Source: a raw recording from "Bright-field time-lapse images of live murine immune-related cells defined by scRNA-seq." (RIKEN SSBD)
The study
Single live mouse cells were filmed in bright field, then isolated with an automated cell picker and profiled by single-cell RNA sequencing, which gave each cell its type. One set covers three cell lines (T cell, leukemia, hematopoietic progenitor), apparently imaged as a mixture (inferred from the file name); another covers primary blood CD4+ T, CD8+ T and B cells.

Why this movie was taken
It is one of many single-cell recordings pairing a cell's label-free appearance over time with its sequencing-defined type. This cell was assigned to the hematopoietic progenitor line. Nikon Ti2-E inverted microscope, 20x objective, one focal plane, 30 frames, 1 min apart (0 to 29 min). Grey levels are optical contrast and depend on focus; there is no reporter. The field is a 32 x 32 µm crop, enlarged 4x from 100 x 100 px (0.08 µm per pixel as shown), with fixed contrast and no frame averaging. The crop appears to be re-centred on the cell in each frame (inferred), so travel across the dish cannot be read. No treatment, stimulus or control is recorded; medium, temperature and substrate are unknown. The recording was not chosen for any event.

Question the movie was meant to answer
What do the outline, size and internal bright-field texture of this cell look like over 29 min, and do they change?

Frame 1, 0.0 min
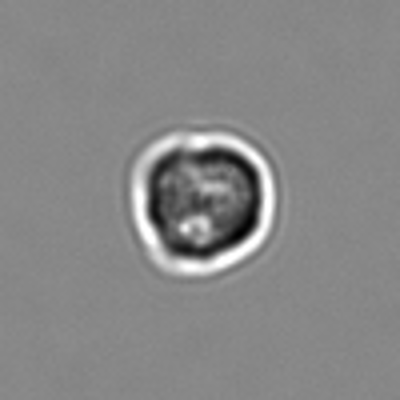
A single hematopoietic progenitor sits alone here, rounded and intact, its outline slightly angular rather than a perfect sphere. Progenitor lines of this kind grow in suspension and divide repeatedly. A large nucleus typically fills most of the cell, leaving a thin rim of cytoplasm with mitochondria and vesicles. Beneath the membrane, an actin-myosin cortex pulls inward against internal pressure and keeps an unattached cell round; local differences in cortical tension or membrane attachment let it dent, ruffle or bleb.

The cell body is about 9–10 µm across, and its sharp, continuous refractile edge suggests that the membrane is intact. The shallow indentation on one side and the flatter stretches opposite it suggest uneven cortical tension, although one frame cannot tell a moving cortex from a fixed shape. Inside, the grainy texture probably combines chromatin and organelles, with no clear nuclear boundary. Near the margin opposite the dent, a compact refractile cluster, bright around a darker centre, could be vesicles, a vacuole or lipid droplets; bright field cannot decide. No cleavage furrow or protruding bleb is visible.

With no stimulus recorded, the next 29 min test how steady shape, size and internal organization are in a cell whose identity comes from its RNA.

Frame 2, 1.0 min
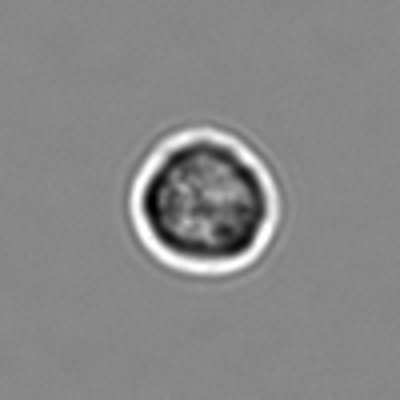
The progenitor's outline is not fixed: within one minute the dent fills out into a blunt peak, and the flattened side opposite rounds into a smooth arc. This answers the question left open by the first frame. Cortical actin in other cells turns over within a few tens of seconds [PMC6080608], so local relaxation where the dent was, with internal pressure pushing the membrane back out, would fit this speed. A rounded, unattached cell could also roll and show a different profile, but the interior keeps much of its arrangement, turned in plane by only about 10°. A large turn is therefore unlikely to have removed the dent, although a small tilt remains possible.

The interior does change locally. The compact refractile cluster loses its bright ring and becomes a dimmer, diffuse patch, while a small dark spot appears beside it. Vesicles may have moved or dispersed, but a slight focus change or tilt could do the same, so the cluster need not have been lost. The body is at most slightly broader, and its edge stays continuous, giving no sign of swelling, rupture or division.

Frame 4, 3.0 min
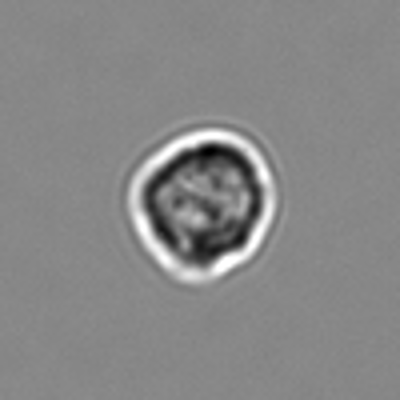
The progenitor keeps remodelling its surface: it first smooths out, then pushes out a low, blunt lobe with a sharp notch beside it. By 2 min the earlier peak is gone and the body is a smooth oval, roughly 1 µm narrower across. The dark spot and bright streak beside it stay near the same margin through that change, so rolling alone is a less likely explanation for the lost peak, and real cortical deformation gains support.

Within the next minute the lobe forms at that same margin, while the opposite flank flattens into an angular shoulder. Probably the cortex contracts at the notch and yields next to it, letting pressure push cytoplasm outward. Dark, textured material reaches into the lobe, whereas a fresh bleb usually starts clear, so a broad cortical bulge fits better. The interior is also rearranged at 3 min, so some rotation may contribute here. The edge remains continuous, with no lasting swelling.

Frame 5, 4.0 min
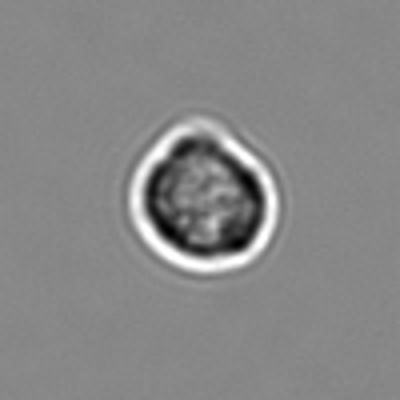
The progenitor has withdrawn its notched lobe within a minute and now carries a peak on the far side, so its bulges are short-lived and do not mark a lasting front. The margin that carried the lobe is a smooth, rounded arc, while a blunt peak rises about 0.7–1 µm above a nearly straight flank. Probably the cortex re-tightened around the first lobe while another weak patch yielded to internal pressure.

The new tip has a fainter refractile edge, consistent with a thinner or sloping region, and a paler interior between dark material at its base. That makes it somewhat more bleb-like than the last lobe, but bright field cannot show whether membrane has detached from cortex. The interior pattern does not stay in place over this minute. A half-turn does not restore it, so the peak is unlikely to be the old lobe carried round. A turn of about 80° fits the outline better and would make the peak an extension of the earlier angular shoulder, but the interior match at that angle is weak, so the site of the new bulge is uncertain. Overall size is about unchanged and no furrow appears.

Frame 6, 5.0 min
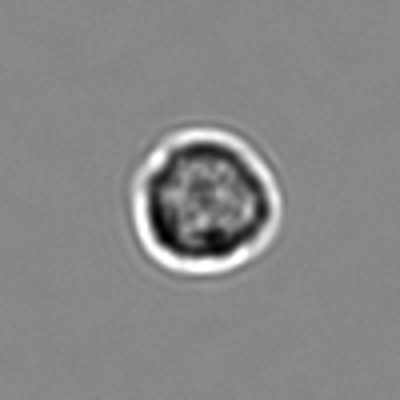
The progenitor has pulled in its peak within a minute, so this bulge, like the earlier lobe, was transient. A smooth, evenly refractile arc replaces the tip, and the body is about 0.5–1 µm shorter along that axis with little change in width. In blebbing cells, a new actin cortex forms inside the bulge and draws the membrane back over 1–2 min [PMC4632591]; this retraction roughly fits that timing, though rolling could also hide a peak.

The cortex remains uneven elsewhere. A small, sharp notch marks the shoulder beside the former peak, and a low bulge with a fainter edge occupies the flank roughly opposite the notch. These are probably neighbouring regions of tighter and more yielding cortex, but edge brightness alone cannot measure tension.

Inside, a dark patch now lies near the margin opposite the former peak, where brighter texture was seen before. Organelle movement, rotation or a focus shift could explain this. No furrow or rupture is visible.

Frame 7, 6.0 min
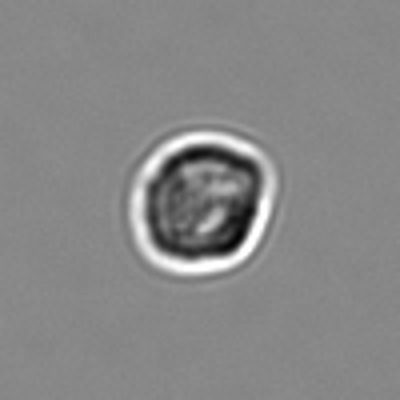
The progenitor's yielding patch now lies further round its surface: the low bulge on one flank has flattened into a taut, nearly straight side, while a blunt corner protrudes from the neighbouring stretch of margin. The fainter edge that marked the old bulge now marks the new one. Cortex may have re-formed and tightened under one patch while the adjoining patch gave way, so that the bulge travelled instead of simply collapsing. In-plane rotation of some 40–50° would carry a bulge the same way and fits the outline and interior somewhat better than no turn, though weakly. A slight inner kink near the opposite shoulder, at about the same place as before, argues against it only if this is the same feature, so the two are not separated. The sharp notch there has largely smoothed out.

Inside, the scattered granular texture gives way to smoother bands, including an oblique bright streak about 2–3 µm long. This could be a fold or cleft in the nucleus, or organelles lined up beside it; tilting or a focus shift would also produce it. Cell size is essentially unchanged, consistent with shape remodelling without swelling.

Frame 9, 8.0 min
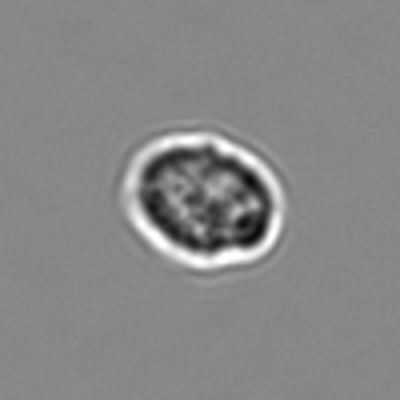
The progenitor now changes its whole-cell shape: after pulling in its blunt corner by 7 min, it stretches into an oval within the next minute. It gains roughly 1.5 µm in length and narrows across the short axis, so this looks more like redistribution of its contents than swelling. A compact dark spot stays near the same end from 7 to 8 min; if it is the same structure, in-plane rotation is less likely, though tilting could still expose a longer profile.

Two shallow notches now indent roughly opposite flanks. The cortex has probably tightened there, pushing cytoplasm toward both ends; the fainter edge at the end away from the dark spot fits a yielding patch. An early cleavage furrow cannot be excluded, but the notches are shallow and no aligned or separated chromosome masses are visible. Deepening in later frames would favour division; disappearance would favour cortical remodelling.

The bright oblique streak was gone by 7 min, weakening the idea of a lasting nuclear cleft.

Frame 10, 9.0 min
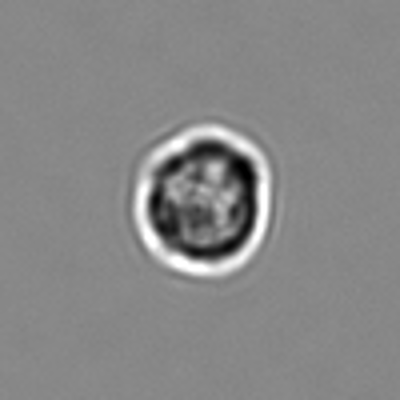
The progenitor has reversed its elongation within a minute, drawing in roughly 1.5–2 µm along the former long axis and broadening across it. Because one dimension shrinks as the other grows, cortical tension has probably evened out and let the contents redistribute, with no clear change in volume. The opposed notches have gone: one flank is now a smooth arc, and a low, blunt cap rises near where the other notch lay, with slight bends on either side. That weighs against the early cleavage furrow considered at 8 min, since a furrow would normally deepen, and favours short-lived cortical contractions.

A small dark spot with a paler crescent outside it remains near the same flank. If it is the same structure, a quarter-turn in plane is unlikely, though the oval could have tipped toward the viewing axis. The interior now shows a darker, more continuous rim around paler granules. Steeper cell sides, tilting or refocusing could explain this, so it does not establish that organelles have moved centrally.

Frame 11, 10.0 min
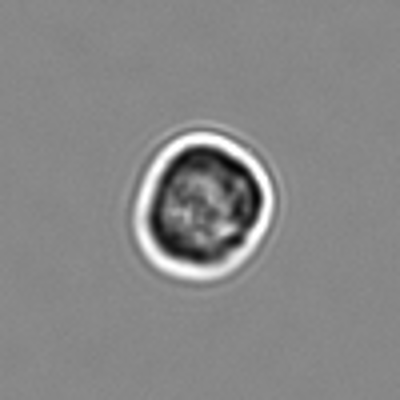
The progenitor has absorbed its low cap and flattened a different stretch of surface, so the cortical remodelling continues without a lasting front. The bends beside the cap are gone and that end is a smooth arc. One flank beside it is straighter, and a shallow inward kink now marks the margin further round, making the body a rounded triangle. Probably the cortex tightened under the cap while a new patch contracted at the kink. Overall dimensions barely change, which again fits redistribution of contents rather than swelling.

The dark spot with its paler outer crescent stays near the same flank. If it is the same structure, a large in-plane turn is unlikely. Just inside the kink, a bright streak sits beside a dark patch; organelles or a membrane fold there could produce this, but bright field cannot tell which. The more even refractile edge suggests a slight focus or height change, so the altered central texture is weak evidence for organelle movement. The kink has no opposed partner to suggest a cleavage furrow.

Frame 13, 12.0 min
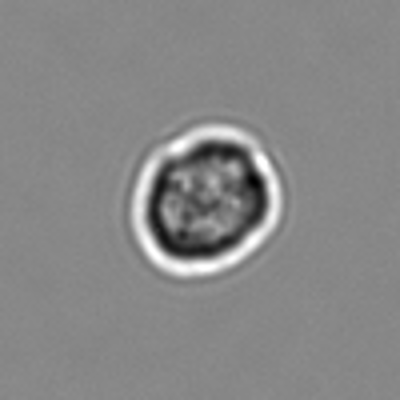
The progenitor relaxes into a smooth oval by 11 min, then within the next minute pushes out a broad cap between two new notches. The earlier inward kink vanishes in the first step, so that contraction was also short-lived. Probably the cortex then tightened at the two notches while the stretch between them yielded to internal pressure. The dark inner rim follows the cap outward, which fits a broad bulge carrying cytoplasm better than a newly detached, clear bleb.

Another flank flattens as the cap rises, and the body broadens by nearly 1 µm with little loss of length. Shape redistribution, slight flattening toward the dish or a focus change could explain this; swelling is not established. The paired notches cut off only a shallow cap, with no separated chromosome masses, so they do not make a convincing cleavage furrow.

A bright central band at 11 min breaks into scattered granules by 12 min, and the dark spot with its pale crescent can no longer be followed confidently, so some rotation or tilting remains possible.

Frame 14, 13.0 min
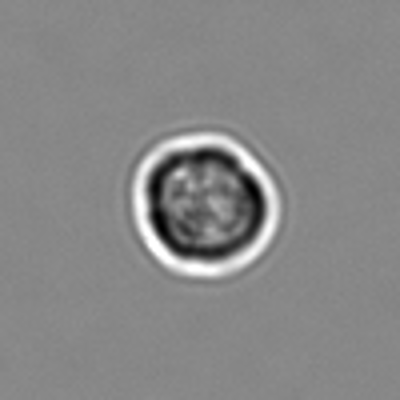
The progenitor draws its broad cap back within a minute and returns to a nearly round body, so this bulge was as brief as the earlier ones. The cap's crown sinks by roughly half a micrometre and one bordering notch smooths out, while the other persists as a shallow kink in a flattened stretch. Probably the cortex re-tightened beneath the cap but remains contracted at the kink. The flank that flattened as the cap rose now rounds outward again, which fits cytoplasm being pushed back there with no obvious volume change.

Loss of one notch without deepening of the other further weakens any case for a cleavage furrow. A bright granule near the smoothed notch and a dark patch near the opposite end keep similar positions; if they are the same structures, large in-plane rotation is unlikely. The paler interior is now more circular, with thin arcs along its border. These could trace the nuclear edge, but refraction from a rounder cell could also produce them.

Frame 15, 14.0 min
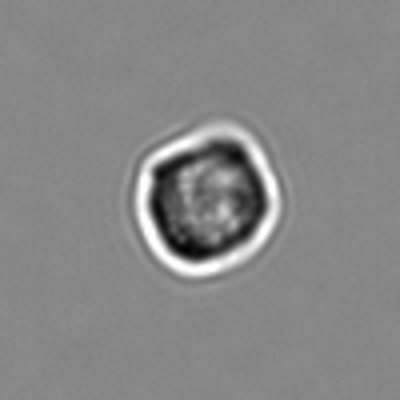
The progenitor becomes angular again within a minute, pushing a blunt peak about 0.7–0.9 µm outward from the stretch that carried the recent cap. The lingering kink is part of this: its margin moves out at least as far as the tip and straightens into a taut flank. The other side of the peak flattens to a sharp corner, and the flank roughly opposite that corner also loses its curve. Probably the cortex released its contraction at the kink while tightening along the flanks, driving cytoplasm into a patch that had only just re-tightened. This suggests that a recently retracted region can yield again, although one repeat does not establish a preferred front.

The peak has a fainter refractile edge, but dark material fills its base, favouring a broad bulge over a clear bleb. Width barely changes as length grows, so neither redistribution nor a small change in height is excluded.

The thin arcs around the pale interior have gone, and a broad grey zone now lies along one flank. This weakens their reading as a stable nuclear edge; the nucleus may have shifted, but tilting or refocusing could also explain it.

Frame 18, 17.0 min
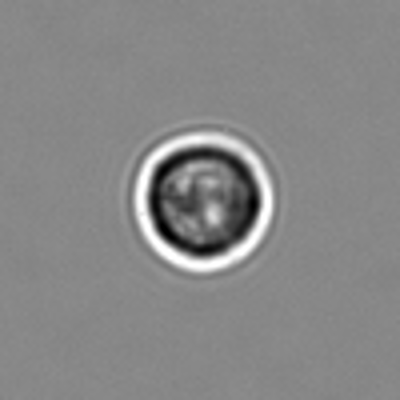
The progenitor pulls in its peak and relaxes into its most circular outline so far, so its cortex is probably under more even tension for now. The peak is already lower and broader at 15 min, with shallow facets on several flanks. By 16 min only faint corners remain, and by 17 min the outline is almost a circle. This smoothing continues for three minutes with no large new bulge, unlike the earlier minute-by-minute switching, though faster changes between frames would be missed.

The longest width falls by about 1.2 µm and the shorter axis does not gain, so the profile loses roughly a tenth of its area. A rounder cell would also stand taller, so the smaller profile need not mean lost volume. Rounding can precede mitosis, but no chromosome plate or furrow is visible, and earlier round phases were brief.

Inside, individual bright patches brighten and fade around dark bands, yet the overall arrangement largely holds: it turns by about 20° from 14 to 15 min and is nearly unturned from 16 to 17 min. The contents seem to settle along with the outline. Thin arcs near the inner border reappear with roundness, as at 13 min, favouring an optical origin over a nuclear edge.

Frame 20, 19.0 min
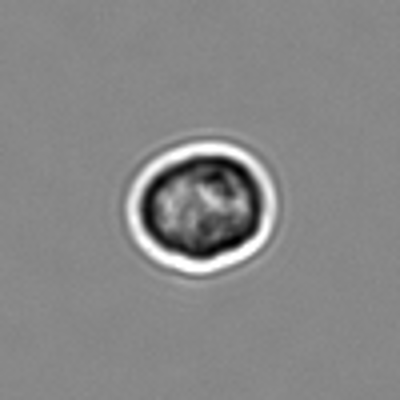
The progenitor ends its round pause and then turns bodily. By 18 min a blunt corner lifts one end slightly and the body becomes a slight oval, with its interior still in place. Within the next minute the oval lies almost across its former direction, and the interior has swung with it by about 70°: a bright streak flanked by dark patches keeps its arrangement once that turn is undone. The apparent shortening along one direction and widening across it, about 1 µm each, is therefore mainly rotation in the plane of view. The cell's own change is smaller, about 0.5 µm longer and 0.3 µm narrower. Flow or the cell's own surface movements could turn an unattached cell; nothing here tells them apart.

The cortex is also active again. A small nub, a few tenths of a micrometre high, now stands between two shallow notches on a flank that was smooth before the turn, so it is new. Cortex has probably contracted at the notches while the patch between them yields; the dark inner rim follows it outward, favouring a small bulge over a clear bleb.

Losing roundness weakens pre-mitotic rounding as an explanation. The preserved pattern shows that the contents can hold their arrangement for a minute while the whole cell moves.

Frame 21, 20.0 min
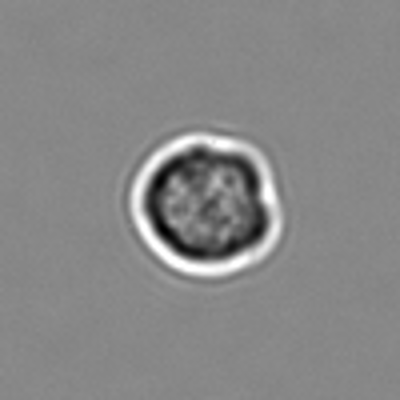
The progenitor now bulges in two neighbouring places at once, after yielding mostly at one patch at a time. Within a minute the small nub sinks into a smooth arc, while two low, rounded lobes rise along one flank with a sharp notch between them. Cortex has probably tightened at the notch and yielded on either side, where the refractile edge is fainter. The dark inner rim follows both lobes, so they look like broad cytoplasm-filled bulges, not clear blebs. The opposite flank stays evenly curved, so the activity is one-sided for now. In-plane turning could have carried the old nub round to become one lobe, but it would not explain the second.

The former short axis lengthens by about 0.9 µm without matching narrowing, and the profile gains roughly a tenth in area. Flattening, tilt or focus could enlarge the profile, so swelling is not established. The notch has no opposed partner, unlike a typical cleavage furrow.

Fine granules replace the streak and dark patches that had survived the cell's turn a minute earlier. The arrangement has been lost from this view, and no simple in-plane turn restores it; tilting, refocusing or real movement of organelles could each explain that.

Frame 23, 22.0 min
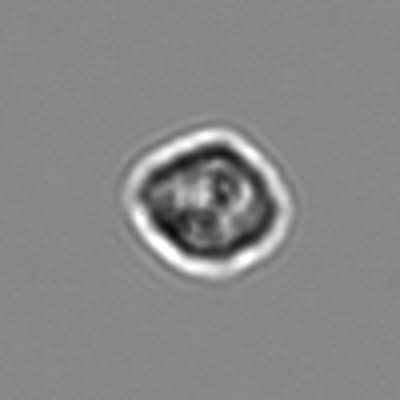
The progenitor shifts its cortical remodelling from one flank to the whole outline, so the one-sided activity at 20 min was brief. By 21 min the two neighbouring lobes have merged into a smooth arc as their notch fills out, while the opposite flank draws into a blunt corner between straightened sides. Within the next minute that corner extends and a second rises roughly opposite, making the body a rounded diamond. Probably cortex tightened along the straight sides and pushed cytoplasm toward both corners, where the refractile edge is fainter and the dark inner rim still follows.

Nearly all the lengthening, about 1.2–1.5 µm, comes in this second minute, without matching narrowing. Flattening, tilt or softer focus could enlarge the profile, so growth is not established. No paired furrow crosses the middle.

A dark ring about 2 µm across with a bright outer crescent now lies inside one flank. It resembles the earlier spot and crescent and could be a vacuole or organelle cluster, but continuity cannot be traced.

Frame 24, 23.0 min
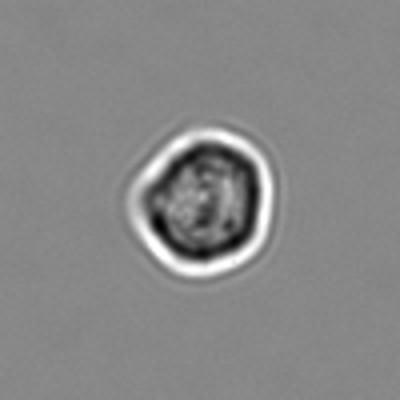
The progenitor gives up its diamond shape within a minute and becomes a rounded body with a single blunt peak. Opposite the peak a steep, nearly straight flank with a sharp refractile edge now stands, so cortex has probably re-formed and contracted there. At the peak the edge is still faint and a small pale spot interrupts the dark inner rim, so this patch is probably yielding. The peak looks like one of the two earlier corners, but the interior pattern fits best if the cell also turned by about 40° in plane. In that case both corners were withdrawn and the peak is a new bulge on a formerly straight side. Either way the corners did not last, and the cortex behaves unequally from place to place.

The longest width falls by about 1.6 µm without matching broadening, undoing the lengthening at 22 min. Such quick reversal argues against growth; the cell may have become taller, tilted or come into sharper focus.

The dark ring and bright crescent have given way to a bright band and a compact dark spot near the flank opposite the peak. The band could be the crescent after a partial turn, or organelles could have moved; a lasting vacuole is not established.

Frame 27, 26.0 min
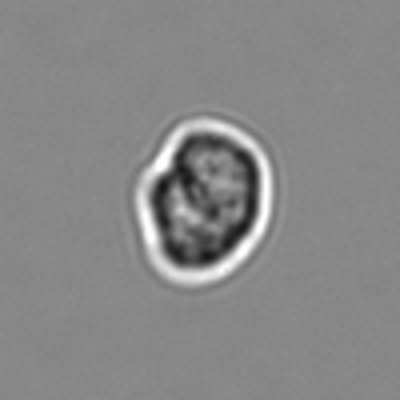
The progenitor rounds up only briefly, then contracts one side into the sharpest indentation so far. By 24 min its peak is gone and the body is nearly circular, so cortical tension has probably evened out; the interior keeps its arrangement but is turned by about 40°, so the cell also rotated as it rounded. At 25 min a slight kink appears on one side and the body lengthens by about half a micrometre. Most of the change comes in the next minute: it becomes a tilted oval, over 1 µm longer, with a deep notch on that side. The faint-edged shoulder beside the notch is probably yielding as neighbouring cortex tightens. The body narrows by only about 0.2 µm, so redistribution within the profile does not account for all the lengthening; a lower, flatter cell could, and swelling is not established.

A dark oblique band runs about 3 µm inward from the notch, between a paler rounded region and a more granular one. It could be a membrane fold or an indented nucleus, though tilting could expose it. A one-sided cleavage furrow is possible, but the opposite flank stays smoothly curved and no separated chromosome masses are visible. Deepening would favour division; disappearance, another transient contraction.

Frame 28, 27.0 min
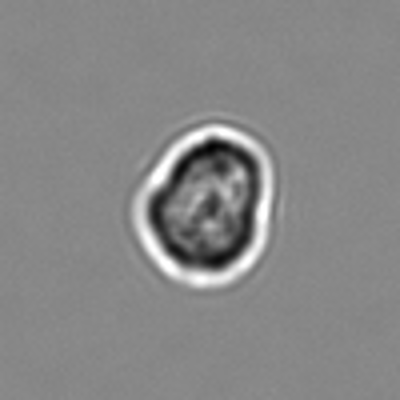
The progenitor partly relaxes its deep indentation and tightens a new patch on the facing flank, so contraction is shifting around the cortex. The old notch survives as a shallower step. Its shoulder still has a faint edge and now bulges slightly further, so cortex there probably continues to yield. Across the cell, a smooth flank acquires a slight kink and the margin beyond it fills out, while the far end draws in by about half a micrometre to a blunt peak. Width barely changes, so nothing suggests swelling.

Two roughly facing indentations revive the question of a cleavage furrow, but the first is relaxing, the second is shallow, and no separated chromosome masses are visible. Transient contractions remain more likely.

The dark oblique band fades along with the notch, leaving a compact central patch and scattered granules. That fits a fold tied to the indentation better than a lasting nuclear cleft, though tilting or refocusing could also erase it.

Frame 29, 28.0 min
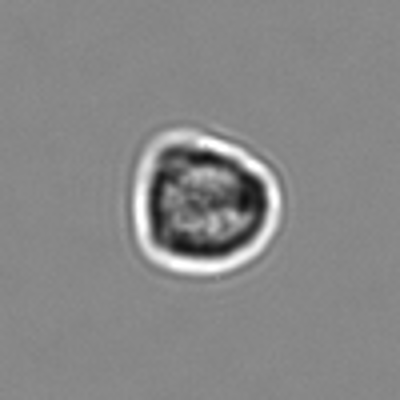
The progenitor no longer shows a pair of facing indentations, which argues against the cleavage furrow considered at 26 and 27 min, since a furrow would normally deepen. Much of the apparent change may be a turn of the whole cell: outline and interior both fit best if it rotated in plane by about 70°, although the interior match alone is weak. On that reading the faint-edged shoulder became the broad, blunt corner seen now, the old notch survives only as the slight kink in the flattened flank beside it, and the facing indentation has smoothed out. The body is shorter by about 1.5 µm along its former long direction and broader by about half a micrometre across it, but its longest width falls by only 0.5 µm, so the real rounding is modest. If the cell did not turn, the cortex instead released its contraction at the notch and then yielded as neighbouring cortex tightened.

Inside the corner, a small pale pocket lies outside a thin dark line and interrupts the dark inner rim. This is more bleb-like than most earlier bulges, but bright field cannot show whether that line is cortex left behind or an internal fold. A compact dark patch near the opposite margin could be the dark spot that lay near the far peak a minute earlier, carried round by the same turn.

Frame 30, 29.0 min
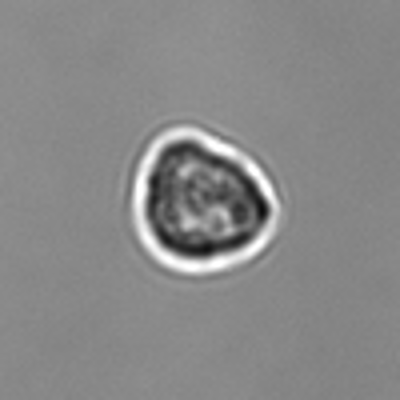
The progenitor ends the recording still remodelling its cortex: the blunt corner narrows into a rounded lobe beside a deeper, shallow-sided kink, while the opposite end draws out from a smooth arc into a blunt point. Cortex has probably tightened along the flank between them, as the faint, yielding edge moves from the old corner to the new point. The lower flank near the old corner rounds outward, and overall dimensions barely change, fitting redistribution of contents.

The pale pocket disappears and a dark rim now follows the lobe. If the pocket was a small bleb, cytoplasm may have refilled it, but an internal fold or tilt remains possible. A dark, roundish body just over 1 µm across lies near the new point, close to the earlier dark patch; it could be a vacuole or organelle cluster.

Across 29 min, this cell's outline changes nearly every minute, without sustained enlargement, rupture, division or a lasting front. Part of the change, in outline and interior alike, comes from the whole cell turning in plane, most clearly between 18 and 19 min; tilt and focus shifts may add to it, and changes within a minute remain unseen.

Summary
This hematopoietic progenitor behaves like a soft, pressurized body in a contractile shell. From other cells, the likely mechanism is that actin-myosin cortex tightens in some places while weaker patches yield to internal pressure, until cortex re-forms there and pulls them back. No label here shows actin or myosin. The cell also turns in the plane of view, so some apparent travel of its bulges is rotation.

The dent at 0 min became a blunt peak by 1 min. A notched lobe at 3 min was withdrawn by 4 min, when a peak stood on the far side, and that peak was gone by 5 min. The cell elongated at 8 min and reversed at 9 min, capped at 12 min, peaked at 14 min, then smoothed to nearly circular by 17 min. It became slightly oval at 18 min, and by 19 min it had turned by about 70° and raised a small nub. Twin lobes followed at 20 min, a rounded diamond at 22 min, near-roundness at 24 min after further turning, and a deep notch at 26 min that was at most a slight kink by 28 min. The cell ended as a rounded triangle, with no completed division, rupture or lasting front.

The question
The movie answers this clearly for outline, partly for size and only weakly for internal texture. The outline changes nearly every minute: angular at 0 and 6 min, rounder at 13 and 17 min, diamond-shaped at 22 min, lobed and pointed at 29 min. The body is about 9–10 µm across at its inner edge. Its profile area stays between about 62 and 73 µm², smallest at 17–19 min and largest at 22 min, with no trend. It lengthens by 1–1.5 µm at times (8, 22 min) but reverses within a minute. Profile width is not volume, so constant volume is unproven. Texture runs from a compact refractile cluster (0 min) through an oblique streak (6 min) to a dark ring (22 min). In several minutes, clearest at 18–19 min, the same pattern reappears turned, so the contents were not reshuffled then; elsewhere rotation, tilt and focus could produce much of the change.

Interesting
1. The bulges are brief and appear around the margin, often with a fainter refractile edge. Another lone progenitor in the dataset bulges in a similar way, while one T-line cell keeps a steadier outline, so imaging alone does not explain it; single cells cannot show a difference between types. It could be unpolarized cortical activity in a cell without a directional cue, or a response to stress or light. I am fairly sure the shape changes are real, but unsure of their cause. Film faster with F-actin and membrane labels, inhibit myosin, vary light dose, and include a viability dye.

2. The cell smooths over 15–17 min, its profile shrinking by about a tenth while its interior stays largely in place, then resumes bulging. This could be a temporary evening-out of cortical tension, or chance; one longer pause makes this low confidence. Hours of recording in many cells with a myosin reporter and a cell-cycle marker would separate these from mitotic rounding.

3. The profile lengthens at 22 min and shrinks at 23 min without matching changes in width. The cell may change height or tilt; true volume change is less likely. Confidence is moderate that the profile changed and low on why. Three-dimensional imaging or quantitative phase with a volume measurement would test it, and a fiducial such as a labelled nucleus would separate turning from remodelling.

